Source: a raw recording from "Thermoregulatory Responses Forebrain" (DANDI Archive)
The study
The authors image the forebrain of head-fixed larval zebrafish by two-photon microscopy, one plane at a time, while a laser warms the fish in a randomly fluctuating wave and the tail is tracked. The collection concerns thermoregulatory responses.

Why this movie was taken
It is one plane (9 of 30, ventral forebrain) from one 7-day-old pigment-free larva (mitfa -/-), one recording of many, not chosen for its content. Left: green, GCaMP6s in neuronal nuclei (elavl3:H2B), slowly brighter with activity; magenta, still mean image of vglut2a:mCherry (glutamatergic neurons). Right: GCaMP6s rise above each pixel's 30th percentile, noise-scaled; fine speckle is photon noise, and edges can flash with fish or eye movement. Neighbouring midbrain, autofluorescent skin and eyes may be in the field. Pixels 1 µm. 150 frames, 0-250 s, about 1.7 s apart; each averages 4 raw frames, with further temporal and spatial smoothing; no motion or bleaching correction. Temperature 24.4-27.4 °C: local highs near 28 s (26.1), 60 s (26.4), 104 s (27.4), 164 s (26.6) and 188 s (26.5); lows near 80 s (24.4) and 144 s (24.8). Tail movements detected: 8-10, 30-32, 95-97 s. Orientation may be rotated or mirrored.

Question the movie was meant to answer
Does neuronal activity in this plane change with temperature or tail movements, and if so where and when?

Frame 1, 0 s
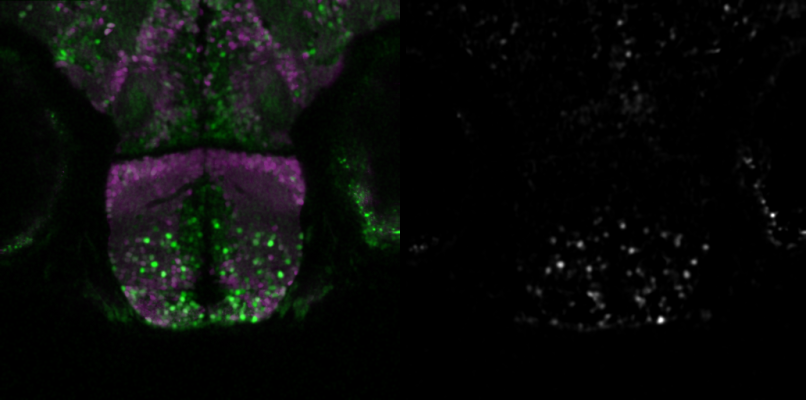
This is the forebrain of a living larva, a bilaterally paired telencephalon lying between the eyes, with the diencephalon and probably midbrain behind it across a dark cleft. The vglut2a:mCherry mean image marks a dense glutamatergic band at the back of the telencephalon, probably pallium, bordering cell-poor neuropil. GCaMP6s nuclei near the midline carry little mCherry and may be subpallial inhibitory neurons. The rounded front end, with mixed cells, is probably olfactory bulb or nearby telencephalon.

In other larval zebrafish work, skin warming excites trigeminal sensory neurons, and heat information reaches forebrain circuits through the hindbrain and other relays, influencing swimming. Here fluctuating warmth tests whether neurons in this plane follow temperature, its rate of change, or tail movement. Nuclear GCaMP6s reports calcium slowly, so each signal outlasts the spikes that caused it.

At 0 s, scattered individual neurons in the front half of both lobes are already above baseline, while the glutamatergic band is almost silent and the diencephalon shows only faint signal near the midline. No tail movement has been detected yet. The pattern could be ongoing activity, a response to scan onset, or unbleached early fluorescence; one frame cannot link it to temperature. Speckle along one eye is probably not neural.

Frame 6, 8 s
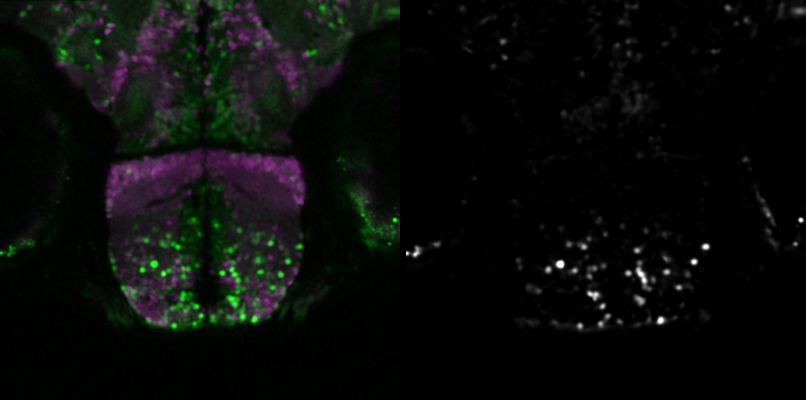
Individual neurons in the front half of the telencephalon are changing calcium independently rather than as one population. One nucleus in one lobe climbs within the first 3 s and stays high. Two near the lateral edge of the opposite lobe brighten one after the other, and a short row of neighbouring nuclei beside the midline rises steadily from about 3 s, most strongly at 7-8 s. Others fade meanwhile, including some of the rearmost active cells. Early fluorescence that merely bleaches cannot explain the rising cells, so that reading from the first note is weakened. Neighbours rising together probably share input or connect locally.

Most of these rises precede the first tail movement, detected at 8-10 s, so the movement did not start them. A broader lift at 8 s may include movement-linked activity, though temporal smoothing and brightening along an eye edge make its timing uncertain. Warming towards the 28 s high is possible but untested. The glutamatergic band remains nearly silent, and the diencephalon's midline signal stays faint.

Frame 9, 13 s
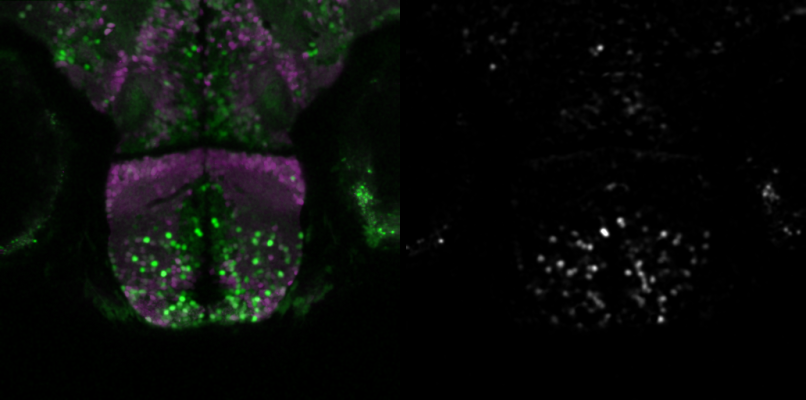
After the 8-10 s tail movement, the set of bright telencephalic neurons changes. The midline row and the strongest cell in the opposite lobe hold through 10 s, then weaken by 13 s, and the lateral pair is already fading at 12 s. Meanwhile two small groups flanking the midline, at the rear of the active zone, appear at 12 s and strengthen, alongside several weaker nuclei in both lobes. One nucleus near the diencephalic midline also brightens.

This could be movement-linked recruitment as the earlier activity decays. However, many unrelated cells dim or appear together, while faint outlines emerge along the cleft and neuropil border and the eye-edge signal changes. The brain therefore probably shifted slightly, bringing different nuclei into the plane, with smoothing spreading the step over several frames. Nuclear GCaMP6s also usually decays slowly, making so broad a loss suspicious. A movement response is not established, nor is one to warmth; the glutamatergic band stays mostly quiet.

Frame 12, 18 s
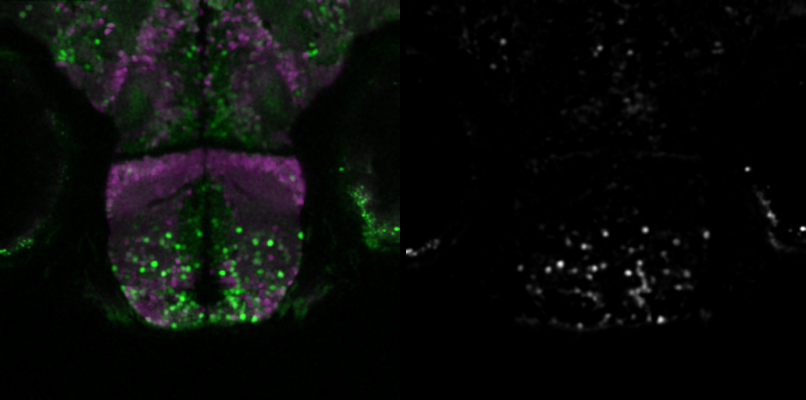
The two small groups flanking the midline, the candidates for movement-linked recruitment, are short-lived: they hold through 15 s, drop sharply by 17 s and are weaker still at 18 s. Meanwhile a nucleus behind the middle of one lobe and another at its lateral edge brighten, as does one in the opposite lobe, while the chain of nuclei beside the midline persists. Neurons are again changing individually, without a lobe-wide rise.

A decaying response to the 8-10 s movement would fit the fading groups. However, the swap coincides with a changed pattern along one eye and a faint outline at the front of the brain, though no tail movement is detected. Persisting nuclei keep their positions, so an eye movement probably nudged the brain in depth rather than sideways. Genuine activity may be mixed in.

A few diencephalic nuclei flicker weakly, and the glutamatergic band stays quiet. Nothing yet shows a shared temperature response.

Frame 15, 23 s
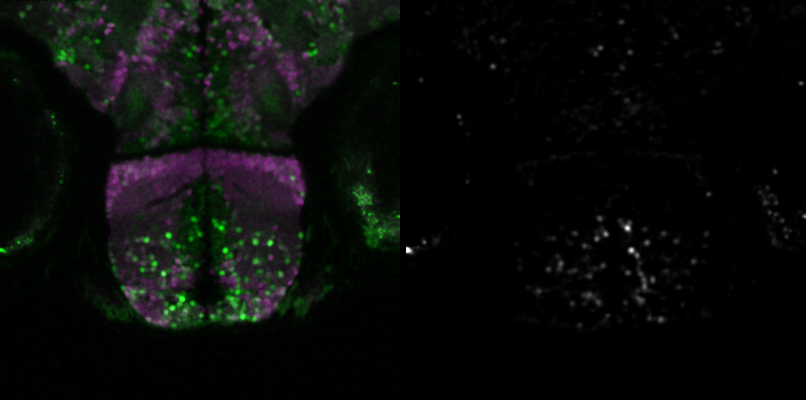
Activity in the telencephalon moves again: many of the nuclei bright at 18 s, including the strongest ones in both lobes, dim together through 20 and 22 s. By 23 s two nuclei beside the midline in one lobe, at the rear of the active zone, have become the brightest. One was already faintly active at 18 s and climbs by 22 s, while the other rises mostly at 22-23 s with weaker neighbours. The chain in front of them persists but weakens.

These neurons may be genuinely recruited as the fish warms towards the 28 s high, and no tail movement is detected here. However, the eye-edge pattern changes on both sides by 22 s and the cleft outline sharpens. Another eye movement has therefore probably tilted the plane, perhaps back towards its 12-15 s depth, when groups in a similar place were bright. That weakens the reading of those groups as movement-linked.

A few more diencephalic and probable midbrain nuclei show weak signal. The glutamatergic band remains quiet, and no lobe-wide rise accompanies warming.

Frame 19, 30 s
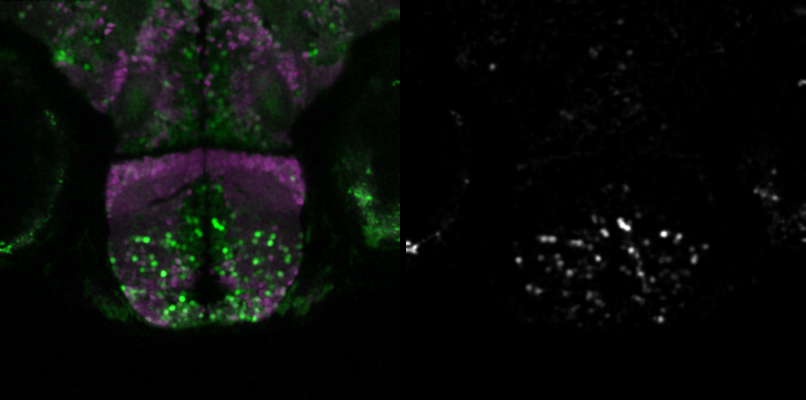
Neurons along the rear of the telencephalic active zone are recruited in both lobes as the fish reaches its 28 s temperature high. The rearmost bright nucleus beside the midline strengthens by 25 s, and an adjoining one catches up by 30 s. A lateral nucleus in the same lobe climbs from 25 to 27 s and stays high, while a pair in the opposite lobe builds more gradually. Other cells take a different course: the second midline nucleus and one lateral to it peak around 25-27 s, then fade, and the chain weakens.

The eye edges and cleft outline stay steady through 29 s, so these staggered changes are probably genuine calcium activity. They precede the tail movement detected at 30-32 s; warmth or movement preparation could drive them, but so could spontaneous activity.

By 30 s the eye-edge pattern changes, the cleft outline fades and several diencephalic nuclei dim, probably because the brain shifted near movement onset. Cells new at 30 s are therefore less trustworthy. The glutamatergic band remains quiet.

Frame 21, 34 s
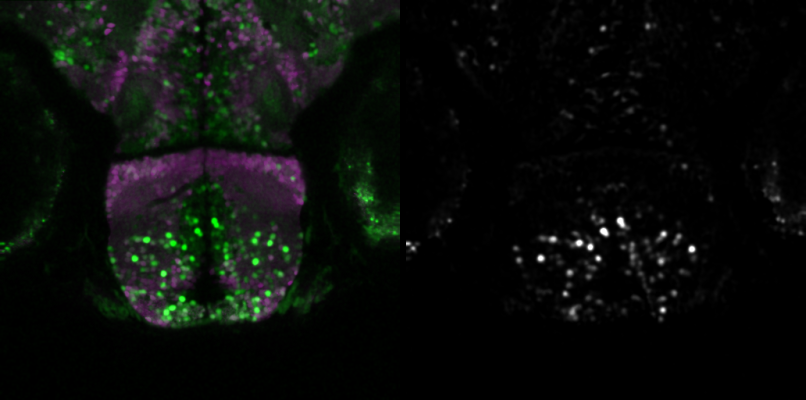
The 30-32 s tail movement is followed by a rise in a set of telencephalic neurons that largely repeats the set raised after the 8-10 s movement. In the lobe opposite the bright midline pair, the rear nucleus beside the midline, two nuclei lateral to it and one further out climb by 32 s and most strengthen or hold at 34 s; all four also rose at 10-15 s. A lateral nucleus in the other lobe rises too. Meanwhile one member of the midline pair, the front end of the chain and the lateral nucleus recruited before 30 s weaken. The rearmost midline nucleus stays bright throughout.

The recurrence makes these neurons candidates for movement-linked input, stronger than after the first movement alone. Warmth outlasting the 28 s high is a weaker explanation, because the rear nucleus stayed low as the fish warmed and rose only from 30 s. However, diencephalic nuclei now appear as small crescents and streaks, some telencephalic cells look drawn out, and the eye edges change. The brain probably shifted with both movements, and the same shift could expose the same nuclei twice.

One lateral nucleus in the glutamatergic band brightens weakly; the rest stays quiet.

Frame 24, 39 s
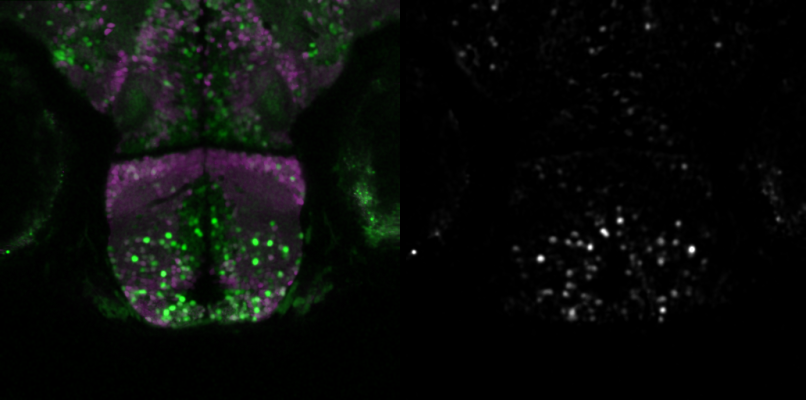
The telencephalic population that was bright after the 30-32 s tail movement is decaying, but unevenly. The rear midline nucleus opposite the earlier pair and a lateral nucleus in each lobe stay bright to 39 s, while the rearmost midline nucleus weakens but remains prominent. Of the two nuclei lateral to the first, the outer drops sharply between 35 and 37 s and the inner weakens more slowly. Several other nuclei in both lobes, and the chain, also fade.

Slow nuclear GCaMP6s decay after movement-linked or warmth-linked spiking could explain the gradual losses, and the persisting cells are probably still firing or clearing calcium slowly. The sharper step by 37 s is less trustworthy: the eye edges dim, the cleft outline returns faintly and an elongated pair gives way to other nuclei nearby, suggesting a partial shift of the plane. No tail movement is detected here.

The glutamatergic band's lateral nucleus stays weakly visible, with only faint companions. No lobe-wide temperature response appears.

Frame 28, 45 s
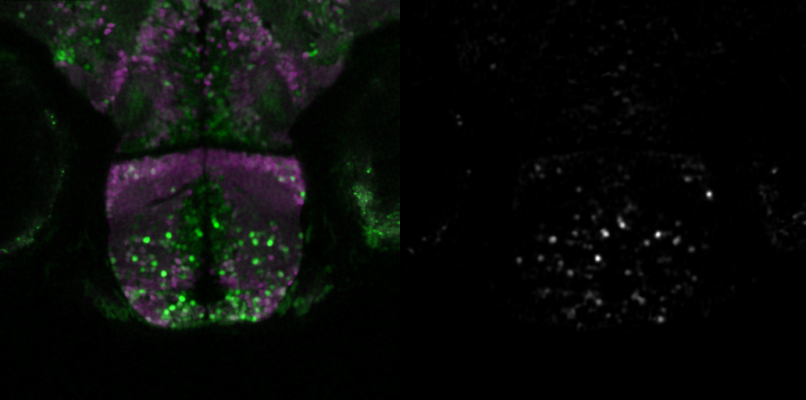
The telencephalic neurons left bright after the 30-32 s tail movement continue to lose calcium signal, and from 44 s others replace them as the fish rewarms. The persistent lateral nucleus in each lobe fades progressively from 39 to 45 s, one reaching a low level sooner than the other, as expected if spiking has subsided and nuclear GCaMP6s is decaying slowly. The rear midline nucleus also dims but remains visible.

On the midline, the rearmost nucleus gives way to the adjoining one that had joined it before the 28 s high: this cell went dark during the brief cooling, at 40 s, and climbs again at 44-45 s. One nucleus nearer the midline in the opposite lobe does the same. No tail movement is detected, and temperature is rising from a 36 s low of 25.3 °C towards a 48 s high of 26.1 °C, so these are candidates for warmth-driven cells, though one repetition is weak evidence.

A nucleus in the middle of one lobe and one at the lateral margin of the glutamatergic band also brighten. The cleft outline sharpens and the eye edges change, so a small plane shift probably contributes. Several other nuclei in the glutamatergic band are faintly visible by 45 s, possibly for that reason, while midbrain signal dims.

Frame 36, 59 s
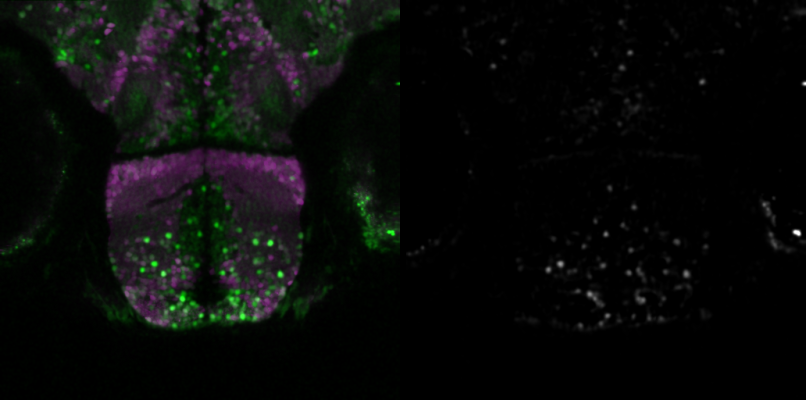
Telencephalic activity beside the midline strengthens and then subsides while the fish stays warm, passing a small high at 48 s (26.1 °C) and a shallow dip at 52 s (25.9 °C) before the 60 s high (26.4 °C). The elongated midline signal climbs to 50 s and is weak by 55-57 s, beginning to recover at 59 s. The mid-lobe nucleus recruited at 44-45 s peaks at 47 s and declines from 50 s, and a small group at the rear tip of the mCherry-poor zone flares at 47-52 s, then disappears. Warmth-linked spiking followed by slow GCaMP6s decay could produce this, but so large a loss for a dip of about 0.2 °C suggests adaptation, a plane shift or spontaneous firing as well. Far fewer neurons are bright at 57-59 s than at 45-50 s, so the population as a whole does not follow absolute temperature.

Other changes are more abrupt. The nucleus at the glutamatergic band's margin nearly vanishes by 50 s while another band nucleus appears, and a small group near the front of one lobe brightens, then is lost by 57 s as nuclei in both lobes emerge. The eye edges change and the front outline appears, so eye-linked plane shifts probably contribute, and the margin nucleus's brief appearance favours displacement over recruitment.

Diencephalic midline nuclei and one lateral nucleus, probably midbrain, become clearer by 59 s. No tail movement is detected.

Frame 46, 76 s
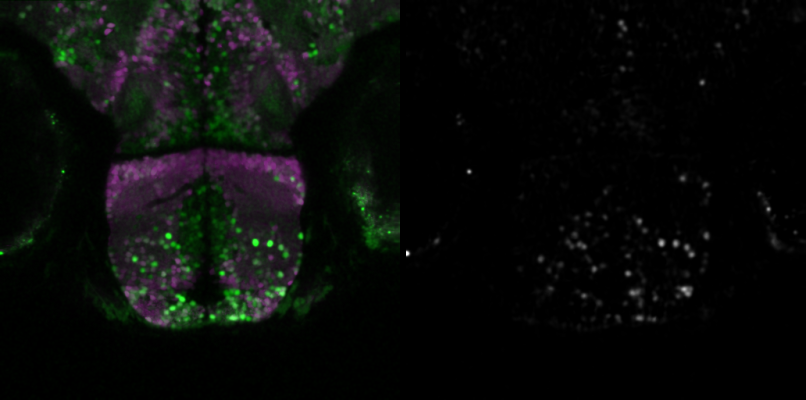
Telencephalic activity passes from a few neurons beside the midline, bright just after the 60 s high, to a different set as the fish cools towards the 80 s low, with no tail movement detected. One nucleus beside the midline flares at 62-64 s, then fades. The elongated midline signal behind it rises again more weakly, peaks at 64 s and is gone by 70 s; since it was also bright around the 28 and 48 s highs, these cells are becoming better candidates for warmth-driven input.

From 67 s a mid-lobe pair and a nucleus at the lateral edge of the same lobe emerge. The pair strengthens to 76 s, joined by two lateral neighbours and a compact group near the front margin. In the opposite lobe, the strongest cells of 59 s decline while several weaker ones appear. The gradual rise makes these neurons candidates for cooling-driven or heat-suppressed cells, although spontaneous firing is not excluded.

The eye edges change by 67 s, and by 76 s they dim as the cleft outline fades, so plane shifts probably contribute at both steps. Nuclei at the glutamatergic band's margin return faintly from 70-72 s and strengthen by 76 s, which modestly reopens genuine recruitment there. The diencephalic midline and lateral nuclei persist without clear temperature tracking.

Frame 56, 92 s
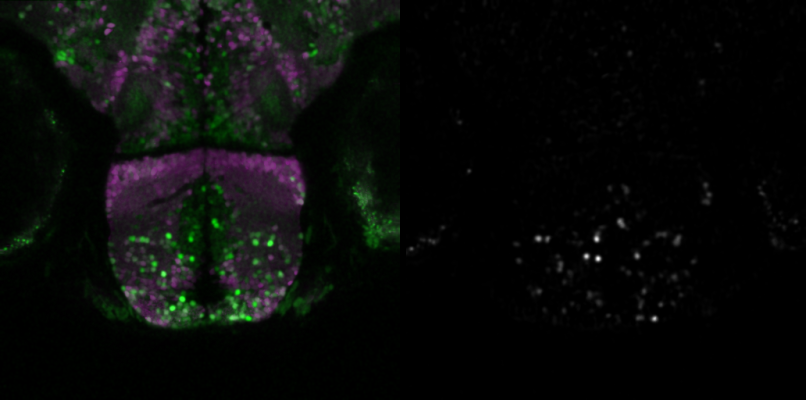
Telencephalic activity passes from the cells raised during cooling to neurons nearer the midline as the fish turns from its 80 s low (24.4 °C) towards the 104 s high. The mid-lobe pair, its lateral neighbours and the front group weaken from 79 s. The pair's inner nucleus is still raised at 84 s and nearly gone by 87-91 s, once temperature climbs. Given slow GCaMP6s clearance, this fits a cell active in the cold as well as one sensitive to falling temperature; a spontaneous burst is also possible.

A nucleus at the rear of the mCherry-poor zone flares briefly at 84-87 s and is gone by 91 s. Another beside the midline rises from 84 s and is brightest at 89-91 s, while a counterpart across the midline peaks at 89 s, then fades. These are candidates for warming-sensitive cells, but few neurons take part and the bouts are short. No tail movement is detected.

From 89-91 s a further midline nucleus and two lateral nuclei climb over several frames, and the elongated midline signal begins to return by 91-92 s, too gradually for a single plane step. Some cells look elongated, so a small shift may add to this. The glutamatergic margin nuclei nearly vanish by 87 s and return faintly at 92 s. Diencephalic midline signal fades despite warming.

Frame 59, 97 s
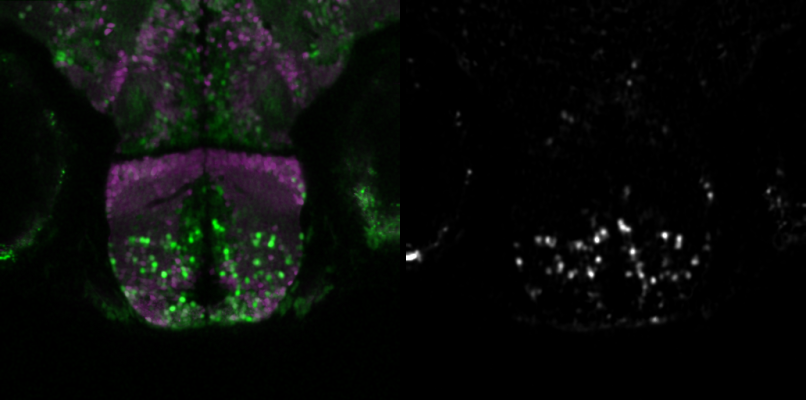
Telencephalic neurons in both lobes brighten together, the broadest rise since the one around the first movement, as the fish moves its tail (95-97 s) while warming towards the 104 s high. The elongated midline signal and a few nuclei strengthen by 94 s, before the movement. By 96-97 s they are joined by mid-lobe and lateral nuclei on both sides and a chain along the midline edge of one lobe. Among them is the rear nucleus beside the midline that brightened after each of the two earlier movements and faded in between; it triples from 94 to 97 s. One of the midline nuclei seen at 92 s is gone by 96 s, and the front-margin nucleus dims.

The rise is therefore probably mixed. The midline signal, already climbing with warmth, is a temperature candidate, while the rear nucleus, returning with a third movement, is a movement candidate. However, one eye edge flares, the front outline appears and the midline signal bends, so a plane shift is probably a large contributor, and a movement that displaced the brain in the same way each time could expose the same nucleus.

A few diencephalic nuclei appear faintly by 97 s. The glutamatergic band stays quiet apart from its margin nuclei.

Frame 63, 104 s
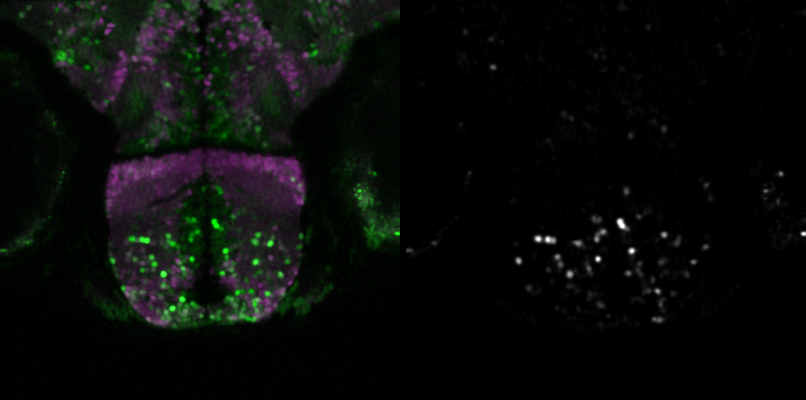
Most telencephalic neurons recruited around the 95-97 s tail movement lose calcium signal while the fish warms to its 104 s high, the hottest point of the recording. They hold or peak at 99-101 s, then fade in both lobes, including the midline-edge chain and the rear nucleus beside the midline that followed all three movements. This argues against these cells simply following absolute temperature; a movement-linked burst, or sensitivity to the rate of warming, fits better. The rear nucleus loses a good third of its rise in five seconds, slow enough for calcium clearance through nuclear GCaMP6s. However, the eye-edge flare drops by 101 s and the front outline disappears by 104 s, so the plane is probably settling back as well.

Other neurons keep up with temperature. A lateral row in one lobe, whose outer two nuclei had emerged at 91-92 s, is brightest at 102-104 s; its middle nucleus builds throughout, while the outermost dips at 97-99 s around the movement. The elongated midline signal is still near its maximum at 104 s, and one nucleus on each side of the midline stays bright. These are the candidates for warmth-driven cells.

The glutamatergic margin nuclei fade, and one probable midbrain nucleus brightens weakly from 102 s.

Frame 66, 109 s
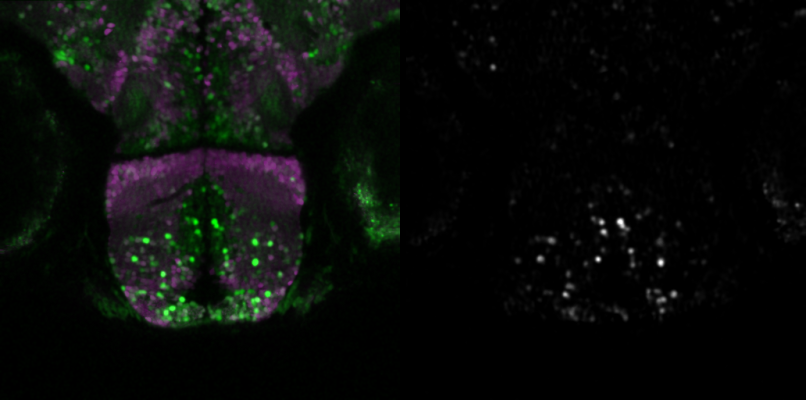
Telencephalic activity shifts again as the fish passes its 104 s high, with some neurons losing calcium while others gain it. The lateral row that had strengthened up to the high already weakens at 106 s and is faint by 109 s, its outer nucleus fading most. This fits neurons driven by warming. However, nuclear GCaMP6s should outlast its spikes, so so prompt a loss suggests that firing slowed before the peak, or that the nuclei left the plane.

In the opposite lobe, a mid-lobe nucleus climbs steadily from barely visible to among the brightest, and a front cluster strengthens. Two nuclei beside the midline in the row's lobe also brighten. These could be delayed heat-responsive or cooling-onset cells, or spontaneously active ones; no tail movement is detected. One eye edge dims by 107 s and the other changes by 109 s, so displacement probably contributes.

The elongated midline signal persists, the probable midbrain nucleus stays visible, and the glutamatergic band is quiet.

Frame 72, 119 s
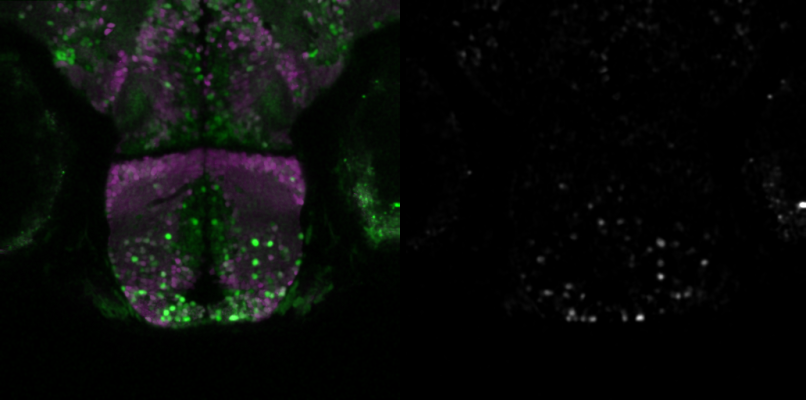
Overall telencephalic activity declines as the fish cools from its 104 s high, with no tail movement detected. The elongated midline signal weakens from 111 s and is faint by 116 s, while its neighbour across the midline peaks around 111-112 s and then fades progressively. The mid-lobe nucleus and the strongest cell near the front of the opposite lobe follow similar courses. Such graded losses fit slow nuclear GCaMP6s decay after warmth-linked spiking, and make a sustained response to cooling unlikely in these cells. Spontaneous bursts could end the same way.

A few neurons go the other way: in the mid-lobe nucleus's lobe, the cell just in front climbs from 114 to 119 s, and the one behind stays raised. These are cooling candidates, as are nuclei brightening at the front margin, though that edge is vulnerable to movement.

One nucleus beside the midline drops abruptly and a lateral one appears by 111 s, as the eye-edge signal changes, so displacement probably contributes. Lateral, probably midbrain, nuclei brighten weakly, then fade by 119 s. The glutamatergic band remains largely quiet.

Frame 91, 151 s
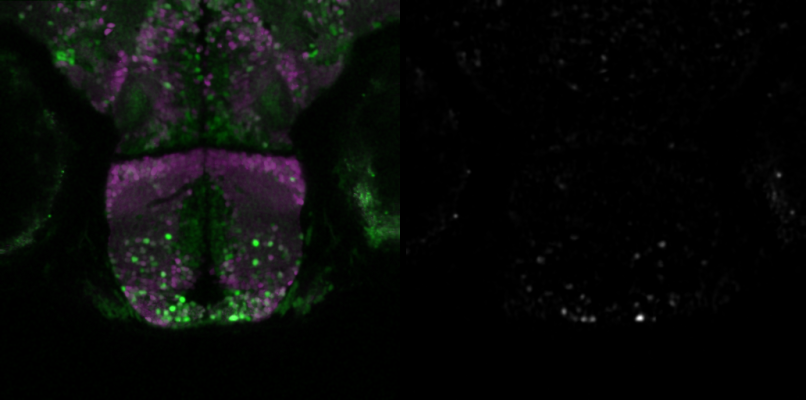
Telencephalic activity falls, rises across both lobes around the 144 s low, then collapses by 151 s, with no tail movement detected. Temperature first recovers slightly, from a 116 s low of 25.9 °C to 26.2 °C at 124 s, before cooling to 24.8 °C at 144 s. The 119 s candidates fade during that recovery, which by itself suits cool-active cells. The later cooling separates them: the cell in front of the mid-lobe nucleus stays dim through the 144 s low, so it does not signal cold, while the one behind returns weakly at 134-136 s and around the low. Several nuclei beside the midline brighten around 124-126 s, at the small high, and one outlasts its neighbours to 129 s; warmth or a brief burst could explain them.

By 141-146 s, mid-lobe, lateral and front nuclei brighten in both lobes. Cold-driven input could explain this, but diencephalic and probable midbrain nuclei and both eye edges brighten too. The lateral nucleus seen at 119 s returns and disappears with the eye-edge signal, and the loss by 151 s is shared by many cells at once. Shifts of the imaging plane therefore probably contribute strongly, so a cold response is not established for most of these cells. The elongated midline signal stays almost dark throughout. The glutamatergic band remains mostly quiet.

